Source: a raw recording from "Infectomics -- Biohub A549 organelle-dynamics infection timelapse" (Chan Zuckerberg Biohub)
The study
Live A549 human lung adenocarcinoma cells carrying fluorescent reporters are filmed by light-sheet fluorescence and label-free microscopy, uninfected or with a virus. With this marker there are 45 dengue fields (five wells) and 9 uninfected fields (one well).

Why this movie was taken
It is one of many routine fields in an archive of organelle dynamics during infection, not chosen for what it shows. Condition: dengue virus, MOI 5. Left panel: green, G3BP1 (cytosolic; gathers in stress granules); magenta, pAL40, a viral infection reporter. From general knowledge, not the record, such flavivirus sensors are anchored in the endoplasmic reticulum and move into the nucleus once cut by the viral protease. Right panel: label-free phase of the same field, one plane; not recorded in frame 42. 67 frames, 30 min apart, 5 to 38 h after infection (archive's 'hours post perturbation'); 0.227 µm per pixel. Virus was added before filming. Fluorescence is a projection that may not span the whole cell depth, reduced in size, gamma 0.7, fixed contrast; bright parts can saturate. Bleaching, drift and focus are uncorrected.

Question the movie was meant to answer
Do the distributions of G3BP1 and the infection reporter, and the cells' appearance, change over this period, and if so when and in which cells?

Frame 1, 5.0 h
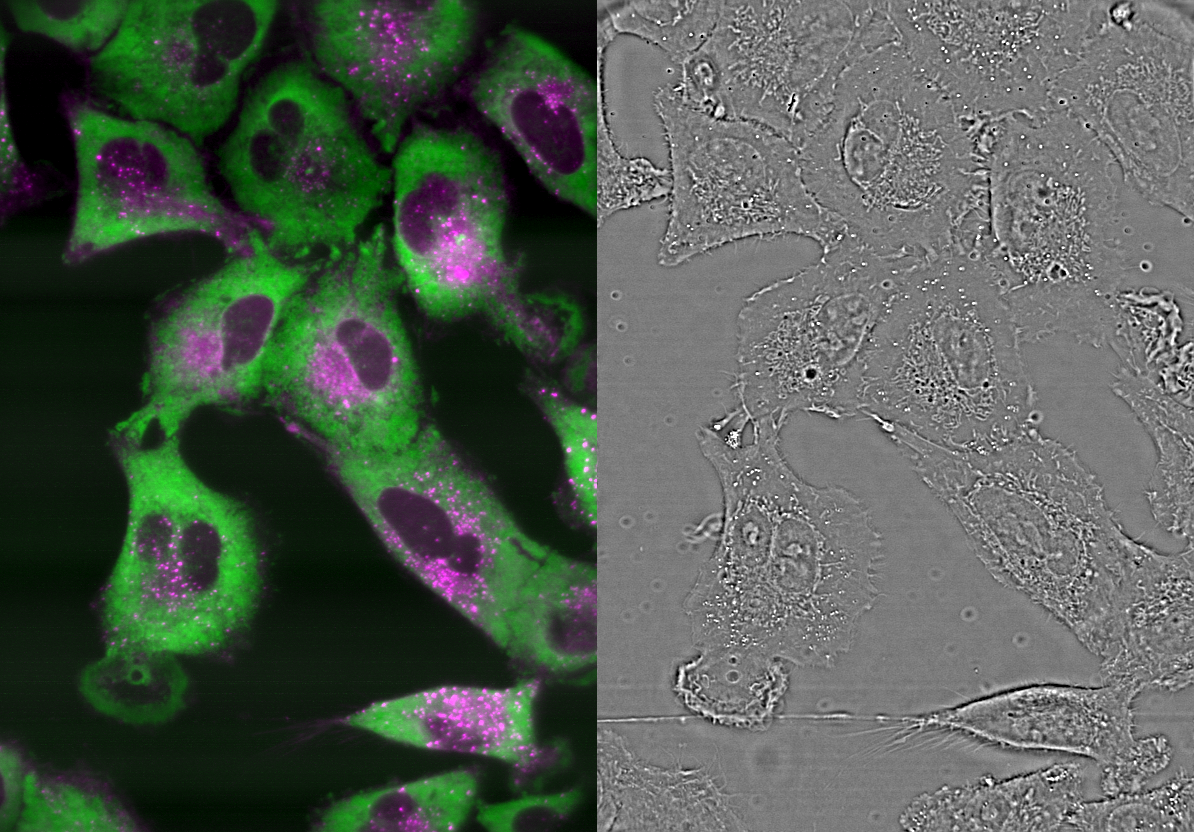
These A549 lung carcinoma cells are at the stage when dengue, if it has entered, would be releasing and translating its genome but would have made little protein. In other work, the viral polyprotein is made at the endoplasmic reticulum, where the NS2B-NS3 protease cuts it and replication compartments form. The pAL40 reporter, if built like other flavivirus sensors, would be cut there too and send its fluorescent part into the nucleus. G3BP1 is an RNA-binding protein that condenses with stalled mRNAs into stress granules when translation initiation is blocked, a response that dengue is known to dampen.

At 5 h the cells look unstressed. G3BP1 fills the cytoplasm smoothly and is excluded from nuclei, with no granules, so translation is probably not broadly arrested. The reporter stays outside the nuclei, as a juxtanuclear haze in some cells and as puncta in others, so there is no sign yet of protease activity. The puncta are probably reporter in endosomes or lysosomes, and their number varies between cells before any visible response. The cells are spread and attached, with one ruffling its edge beside a two-lobed or double nucleus, and a narrow, puncta-rich cell trailing thin retraction fibres. Which cells are infected cannot yet be told.

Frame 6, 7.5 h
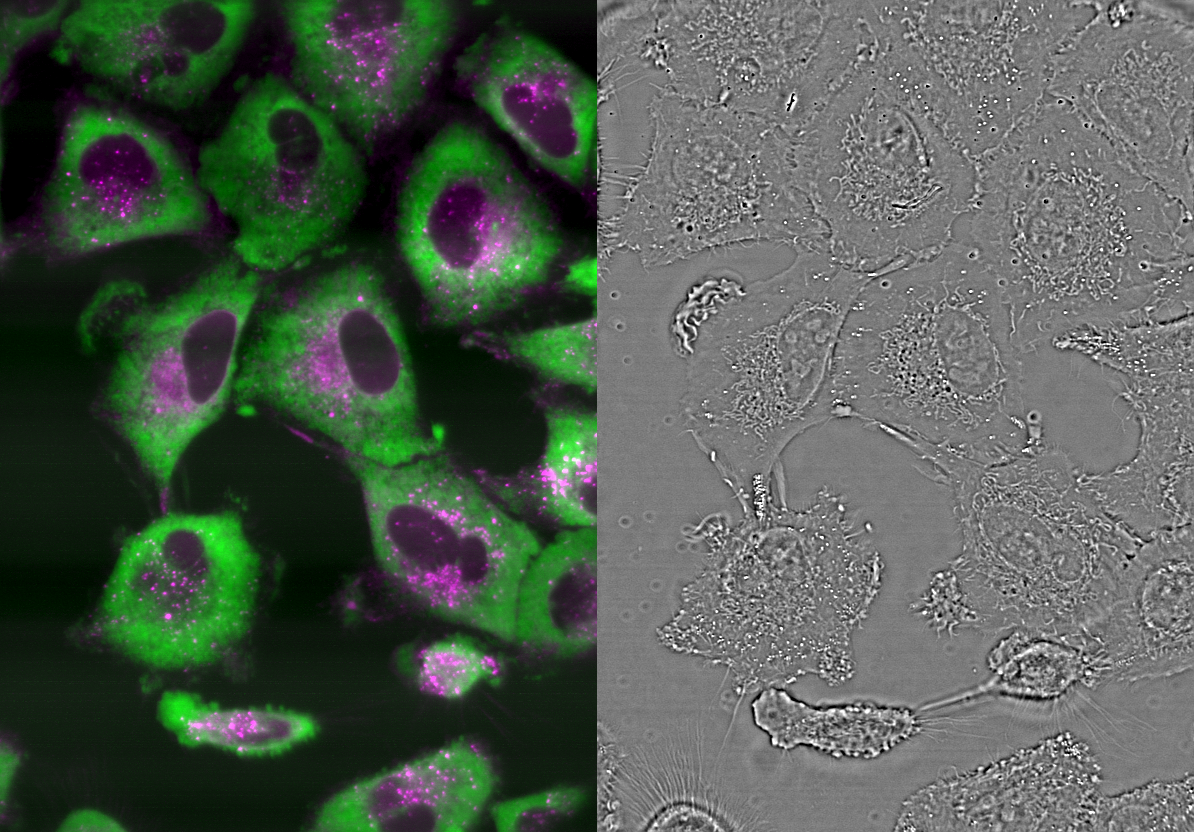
The infected culture is still behaving like a growing, motile epithelium, with no visible response to virus. The narrow, puncta-rich cell probably divided: it drew in to a teardrop by 6.5 h, blebbed vigorously at 7.0 h, and at 7.5 h two small cells lie in its place, joined by a thin bridge, with reporter puncta in both. Blebbing and a bridge fit cytokinesis, though no chromosomes are marked and the sampling skipped any metaphase. At the lower edge another cell has just rounded up, leaving a halo of retraction fibres, probably on entering mitosis.

The cell with the two-lobed or double nucleus pulled away from its neighbour as their connection thinned, and became more compact, which looks like ordinary adhesion turnover.

G3BP1 stays diffuse even through this rounding, so no granules mark a translation block. The reporter remains juxtanuclear or punctate, with nuclei no brighter, so protease activity is still undetected.

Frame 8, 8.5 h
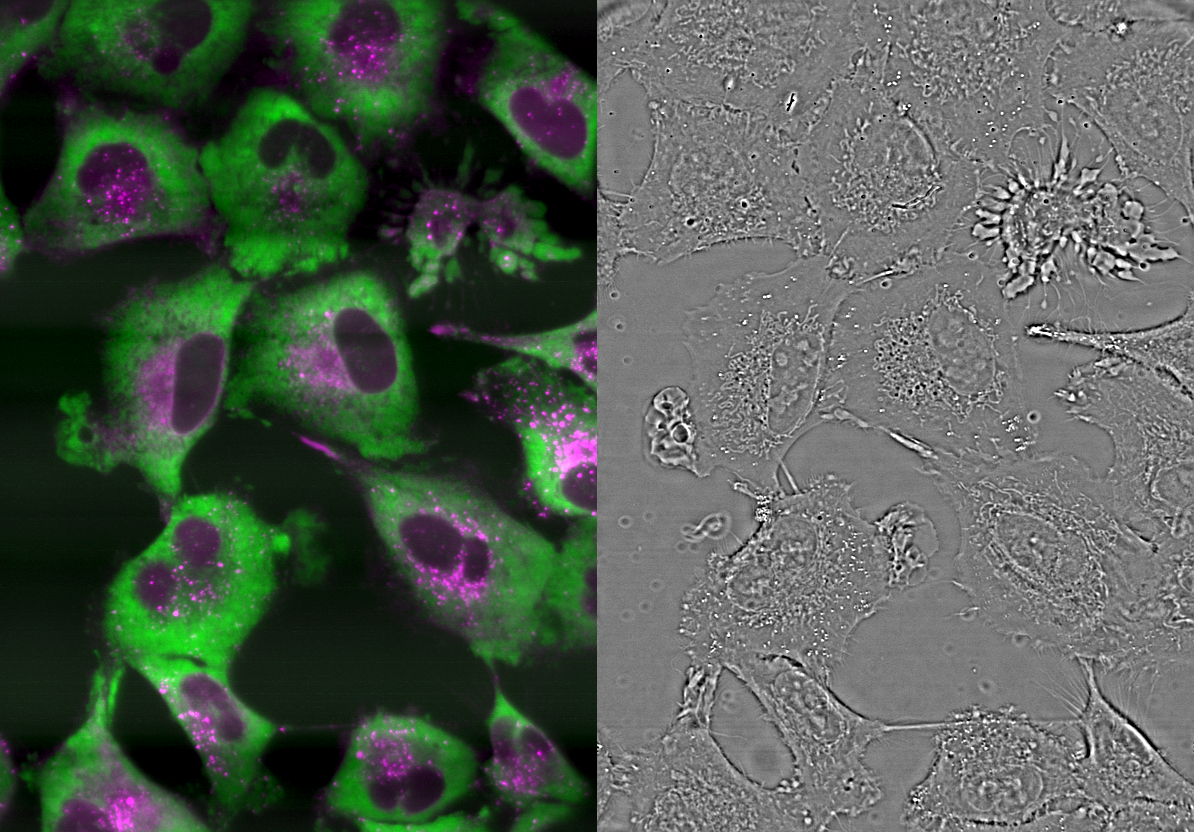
The culture is still cycling, and another cell appears to go through most of mitosis within an hour. The spread cell near the top was flat with a clear nucleus at 7.5 h. By 8.0 h it had rounded up on a halo of retraction fibres, and G3BP1 extended across it without a nuclear gap, as expected once the nuclear envelope breaks down. At 8.5 h it has two lobes fringed with blebs, probably cytokinesis, when cortical tension pushes blebs outward. Apoptosis could also bleb; respreading would exclude it. Its dimmer G3BP1 may reflect height beyond the imaged depth.

The earlier pair now looks firmly like daughters: both had flattened around visible nuclei by 8.0 h and are moving apart, still joined by a long, thin bridge, so abscission lags respreading.

The compact cell is binucleate, its two nuclei now distinct, perhaps from an earlier failed cytokinesis.

G3BP1 forms no granules, and the reporter shows no clear nuclear shift, so virus has not visibly stopped division in these cells.

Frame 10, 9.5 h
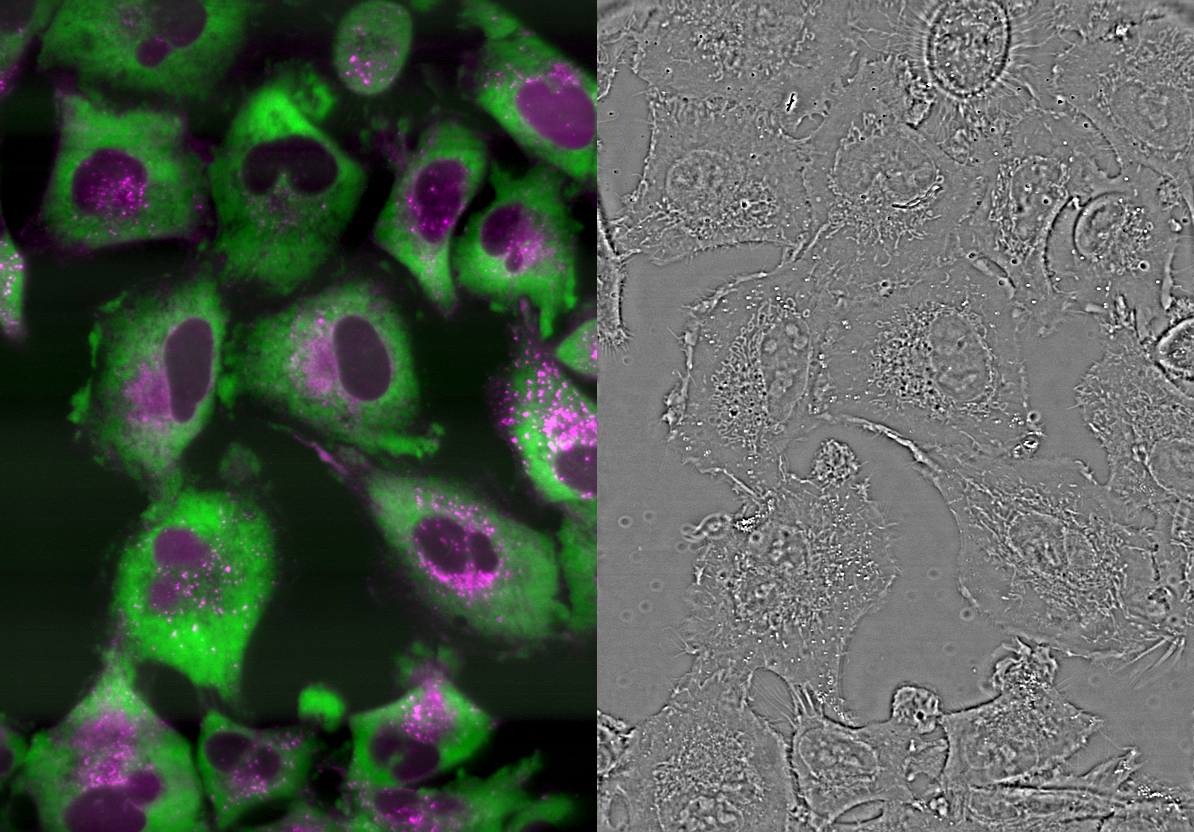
Dengue protease activity may now be showing in one cell while its neighbours still divide. The large nucleus at the upper right is filling with diffuse reporter: its level about doubles between 7.0 and 9.5 h, most steeply after 8.5 h, while the nucleus keeps its size and the large central nucleus shows no comparable rise. Early cleavage is the likely reading. In other dengue-infected cells an ER-anchored reporter of this type began entering nuclei at about 8 h [PMC9640912], and uninfected fields of this experiment show no comparable lasting filling. A change in focus could add signal; persistence would argue against it.

Cytokinesis is the firm reading for the blebbing cell near the top. By 9.0 h two daughters had flattened side by side, each with a nucleus that excludes G3BP1, and both remain intact at 9.5 h, which argues against apoptosis. Their G3BP1 brightened as they spread, fitting the idea that the rounded cell stood partly above the imaged depth. The earlier daughters' long bridge is no longer visible from 9.0 h, so it has probably been cut or broken.

A neighbour at the top edge was still flat at 9.0 h. It is now an oval with retraction fibres and no nuclear gap in G3BP1, probably entering mitosis. G3BP1 forms no granules.

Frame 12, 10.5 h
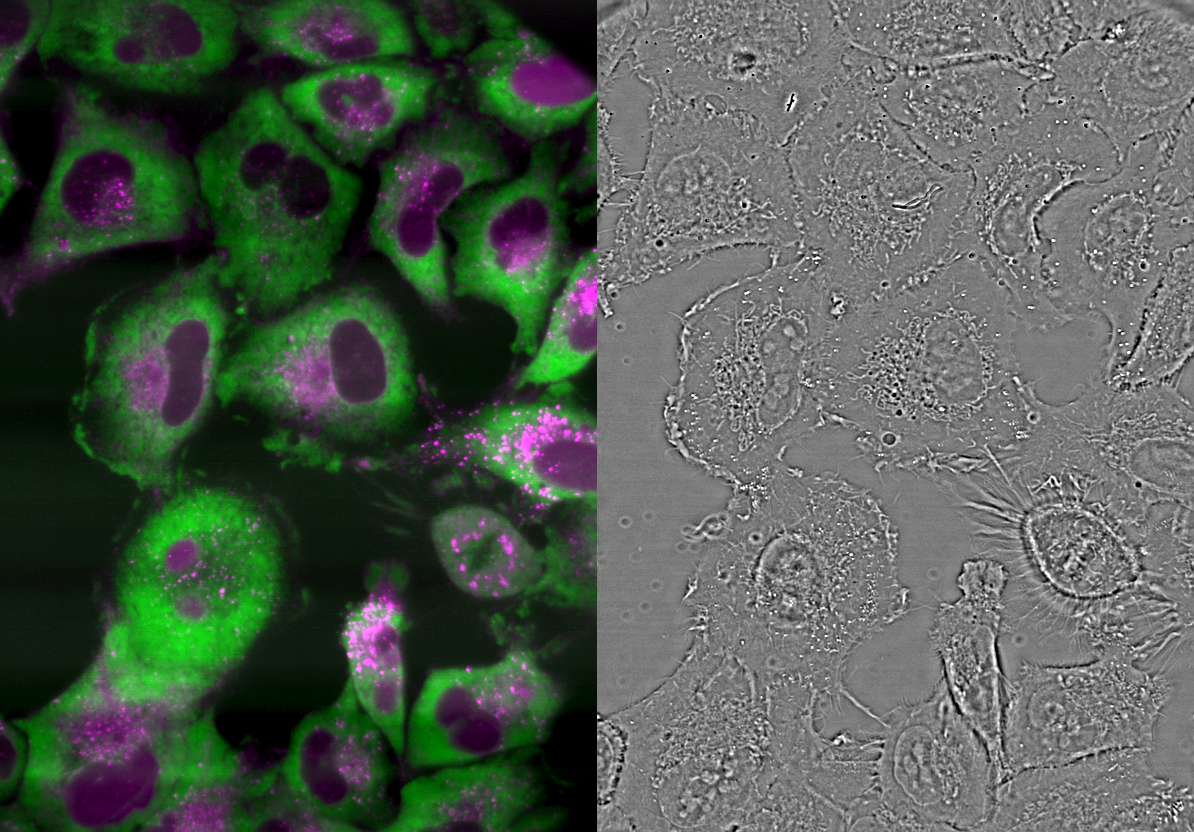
Mitosis continues to run at a normal pace. The rounded cell at the top edge has divided: two adjoining, lobed cells replaced it by 10.0 h, and by 10.5 h both had flattened around nuclei that exclude G3BP1, confirming the earlier reading. A second cell, still spread around a lobed nucleus at 10.0 h, rounded up within the next half hour, leaving long retraction fibres. Its nuclear gap is gone, and its reporter puncta ring a central zone containing a faint G3BP1-poor bar. This is probably a metaphase plate and spindle pushing vesicles aside, though chromosomes are unmarked.

A narrow, puncta-rich cell has pushed up between two cells at the lower edge, so motility also persists. In the binucleate cell, the nuclear gaps look smaller, perhaps because cytoplasm now overlies them.

G3BP1 remains free of granules. The upper-right nucleus holds the reporter it gained by 9.5 h, with only a slight further increase although the cell has changed shape, which supports cleavage over a passing focus effect. The nucleus of the puncta-rich cell at the right also holds about twice as much reporter as the dim nuclei nearby.

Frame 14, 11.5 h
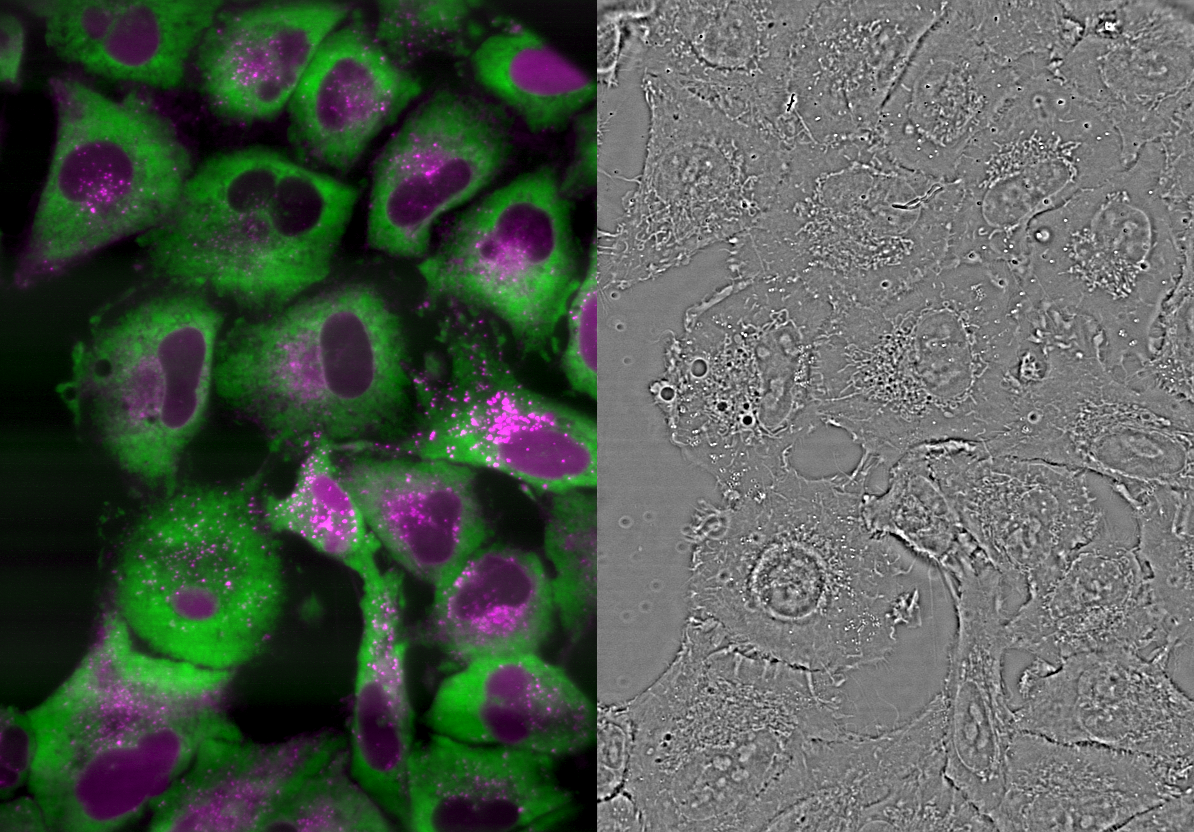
The reporter-ringed rounded cell completed division, supporting the metaphase reading. Two daughters lie in its place by 11.0 h, each with a nucleus that excludes G3BP1, and they flatten and spread by 11.5 h. Puncta reappear beside both nuclei, probably because vesicles gather around the centrosome again as interphase microtubules return.

Reporter is now climbing in more nuclei. In the puncta-rich cell at the right, nuclear reporter has risen by about a third since 10.5 h, and the nucleus of the narrow, puncta-rich migrating cell is bright too, while the upper-right nucleus has levelled off. Such staggered onset fits protease activity beginning at a different time in each cell. G3BP1 stays granule-free.

The narrow cell pulled free of its lower neighbours. It was compact and blebby at 11.0 h, then spread against one new daughter. The cell below has stretched upward along the same route.

One cell at the left gained a vacuole by 11.0 h and several by 11.5 h; at least one excludes G3BP1. With its ruffled edge, macropinocytosis is plausible, but this is not specific to infection.

The binucleate cell shows only one clear G3BP1 gap within its domed centre, probably because cytoplasm now covers the second nucleus.

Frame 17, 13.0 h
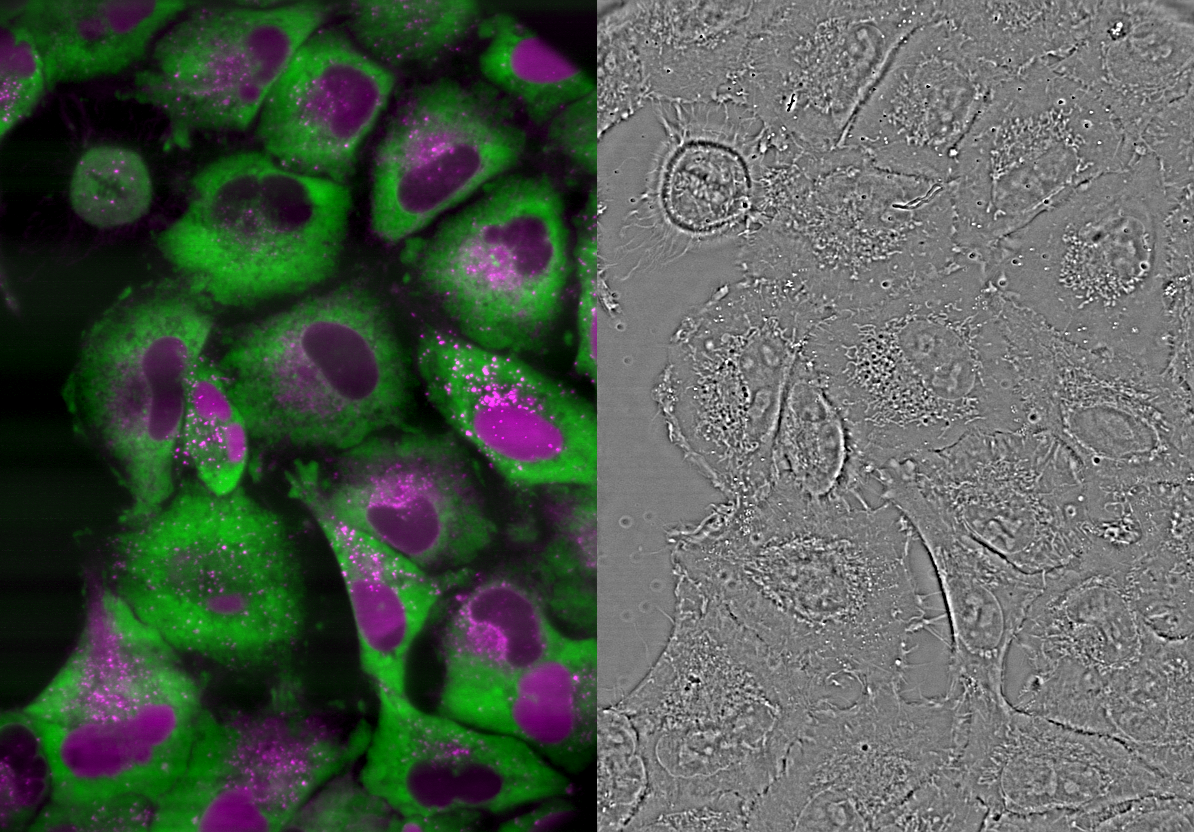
Reporter is now building up in the nuclei of several more cells, as expected if dengue protease activity begins unevenly across the culture. From 11.5 to 13.0 h the nucleus of the puncta-rich cell at the right brightens by about two thirds, that of the broad lower-left cell by about as much, and those of the elongated cell climbing from the lower edge and the strongly G3BP1-positive cell at lower right also fill. The large central nucleus and several others stay dim. Some of these cells changed shape, and thicker nuclei or a shift in focus could add signal, but nuclei in uninfected fields filmed over the same hours stay dim through similar movements, which favours cleavage.

G3BP1 remains diffuse in the brightening cells, so any viral translation has not provoked visible stress granules.

The upper-left cell, still flat at 12.5 h, rounds up on retraction fibres by 13.0 h with no clear nuclear gap, probably entering mitosis. The left cell's large vacuoles have gone by 12.5 h, fitting transient macropinosomes rather than lasting viral damage. The small puncta-rich cell keeps migrating, its nucleus now bilobed or double.

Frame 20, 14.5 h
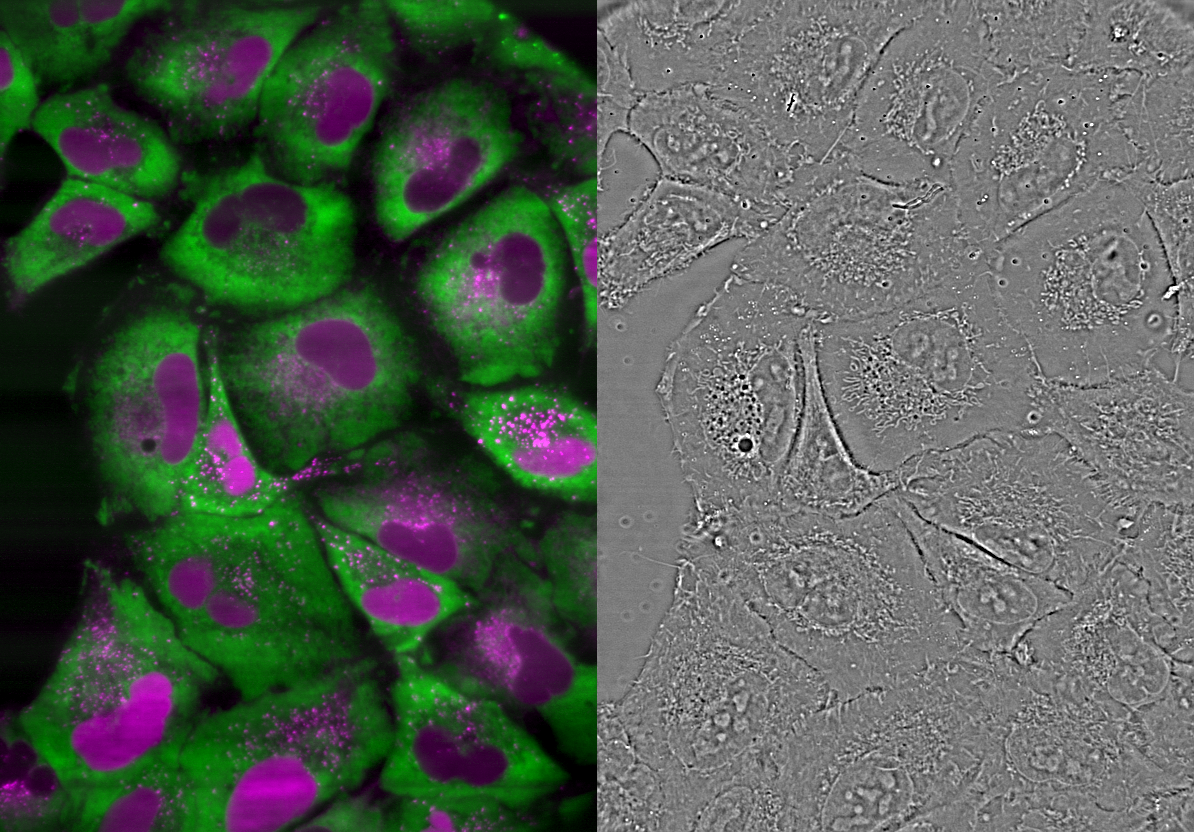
The first G3BP1 granules appear, in the cell at the upper-right edge whose nucleus was the earliest to fill with reporter. Its G3BP1 is smooth at 13.5 h, but by 14.0 h discrete foci stud the cytoplasm and they are still there at 14.5 h as the nucleus slips out of view. Translation has probably stalled there some five hours after its reporter began to rise, perhaps through PKR sensing viral double-stranded RNA, though the cell is also contracting and its later course cannot be followed. G3BP1 is smooth in the other cells.

Nuclear reporter rises well beyond the early cells. Between 13.0 and 14.5 h it more than doubles in the large central nucleus, the left cell and the lower-left cell. Uninfected fields show no such rise, so spreading protease activity explains it better than a general leak. The elongated cell shortens, turns and respreads while its nucleus stays bright, so cell shape alone is a weak explanation.

The upper-left cell did divide: two flat daughters replace it by 13.5 h and then elongate apart. The broad cell below centre spreads into the neighbouring gap and shows both of its nuclei again. The small puncta-rich cell sends a vesicle-filled process between its neighbours. Vacuoles are again prominent in the left cell, one of them large and G3BP1-free by 14.5 h.

